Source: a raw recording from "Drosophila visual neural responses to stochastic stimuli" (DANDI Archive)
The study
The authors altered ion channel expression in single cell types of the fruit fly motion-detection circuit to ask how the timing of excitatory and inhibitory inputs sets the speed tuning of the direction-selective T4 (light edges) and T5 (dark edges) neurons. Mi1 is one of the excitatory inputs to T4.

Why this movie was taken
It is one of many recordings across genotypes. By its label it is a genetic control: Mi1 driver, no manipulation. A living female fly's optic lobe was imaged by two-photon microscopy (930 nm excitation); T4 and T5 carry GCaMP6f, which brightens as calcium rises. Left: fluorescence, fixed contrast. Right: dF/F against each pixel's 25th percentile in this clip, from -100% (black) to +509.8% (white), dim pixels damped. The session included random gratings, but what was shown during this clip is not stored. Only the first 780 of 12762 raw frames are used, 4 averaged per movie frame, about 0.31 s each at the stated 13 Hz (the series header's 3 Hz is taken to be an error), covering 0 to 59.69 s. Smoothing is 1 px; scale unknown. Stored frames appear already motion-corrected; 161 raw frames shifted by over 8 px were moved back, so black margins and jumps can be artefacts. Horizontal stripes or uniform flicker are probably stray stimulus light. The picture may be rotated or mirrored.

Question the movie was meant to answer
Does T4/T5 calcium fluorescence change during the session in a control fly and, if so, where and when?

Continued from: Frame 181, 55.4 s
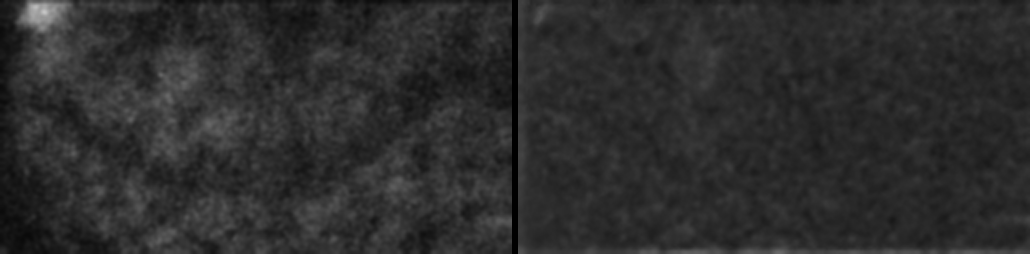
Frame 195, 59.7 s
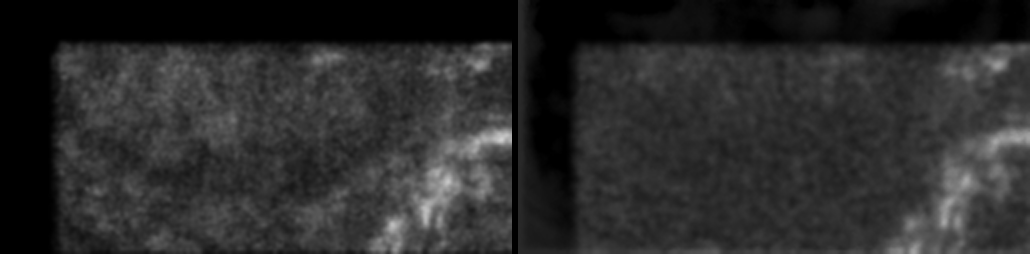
T4/T5 calcium rises from rest again, and activity extends gradually along the outer band while a second, roughly parallel group responds inside it. The population is quiet at 56.0 s. At 56.9 s outer-band arbors at the lower field edge are bright and an oblique neuropil band is faint. By 57.5 s a neighbouring outer-band clump and the oblique band are strong. By 58.2 s the outer band lights farther along, while the oblique band's inner end fades. At 59.7 s the first clump is weaker and a thin arc beyond the second is brightest.

The second clump keeps its place, so columns driven in turn by slow or changing motion would fit. Displacement begins at 58.5 s, but the arc is already present in the nearly aligned frame at 58.2 s and the resting texture still matches at 59.7 s, so new neurites entering focus are an unlikely explanation.

This is a close repeat of 8 to 10.2 s: the same sites respond in the same order about 49.2 s later, four times the 12.3 s spacing, and a similar frame displacement follows each time. A repeating stimulus cycle would explain this. The displacement may then be a registration error triggered by the bright activity, or a movement evoked by the stimulus. Control T4/T5 activity is therefore local, transient and recurrent, and probably stimulus-driven, although the stimulus itself is not recorded.

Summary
T4 and T5 neurons compare fast and differently timed inputs from neighbouring points in space. From other work, motion in a cell's preferred direction depolarises it, calcium enters, and GCaMP6f brightens. In this control fly the population starts near rest (0 s), and small neurite groups flicker until 7.7 s. Strong bouts then follow about every 12.3 s. From 8 s far-side groups respond, and at 11 to 13.2 s activity advances through the central neuropil and outer band, away from the bright corner. After local activity at 16–22 s, a far-side mesh responds and a second double sweep runs the same way at 23.4–25.5 s. Small groups take turns at 28–33 s. At 34.2–36.3 s and again at 46.2–48.3 s activity sweeps the opposite way, toward the bright corner; far-side groups follow and outlast each sweep. Rest returns at 44.0 and 55.4 s, and from 56.9 s the far-side pattern of 8–10 s repeats. Most groups dim within about a second, consistent with repolarisation and calcium clearance. Successive retinotopic columns driven by edges or bars moving in one direction and then the other would explain the sweeps, but the stimulus is unknown.

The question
Yes: T4/T5 calcium fluorescence changes repeatedly, in local groups of the central neuropil, lower strip and outer band, with near-rest intervals around 0, 27.4, 44.0 and 55.4 s. The best evidence is 24.3–24.9, 35.4–36.3 and 46.2–47.7 s, when arbors brighten and dim in sequence while the bright corner or other groups hold their place. At 46.2 s one group rises strongly while the opposite half stays quiet, which excludes uniform stray light. Signal sizes at 9–15, 23.7, 25.5, 33.8 and 59 s are less exact because those frames are displaced, although the resting texture shows that the plane had probably not changed. Three other control flies have bouts at similar times, which points to a shared visual stimulus. The movie cannot show what that stimulus was, separate T4 from T5, or reveal speed tuning.

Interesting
1. Two arbor regions advance together at 11–13, 24–25.5 and 46.5–48 s, whereas at 35.4 s the upper one drops out. They may be matching columns in different layers, or dendrites and axons of the same cells. I am confident of the sequences and of their reversal, not of the anatomy. Layer markers, separate T4 and T5 drivers and single edges in known directions would test this.

2. A far-side mesh peaks at 37.8–38.2 s and still holds about 40% of its peak at 41.5 s, and a ring stays elevated from 49.5 to 51.7 s, longer than most groups. This could mean repeated local input or slower calcium clearance. Confidence is moderate. Brief, stimulus-locked flashes and voltage imaging would separate these.

3. The far-side sequence of 8–10.2 s returns about 49.2 s later at the same sites, and each time a similar frame displacement follows. A repeating stimulus cycle is likely, since another control fly repeats its own pattern at nearly the same interval without displaced frames. The displacement is therefore probably a consequence, either a registration error triggered by bright activity or a movement evoked by the stimulus. I am fairly confident of the cycle, less of the displacement's origin. Stimulus timestamps, a calcium-insensitive red marker and tracking of the fly would test both.

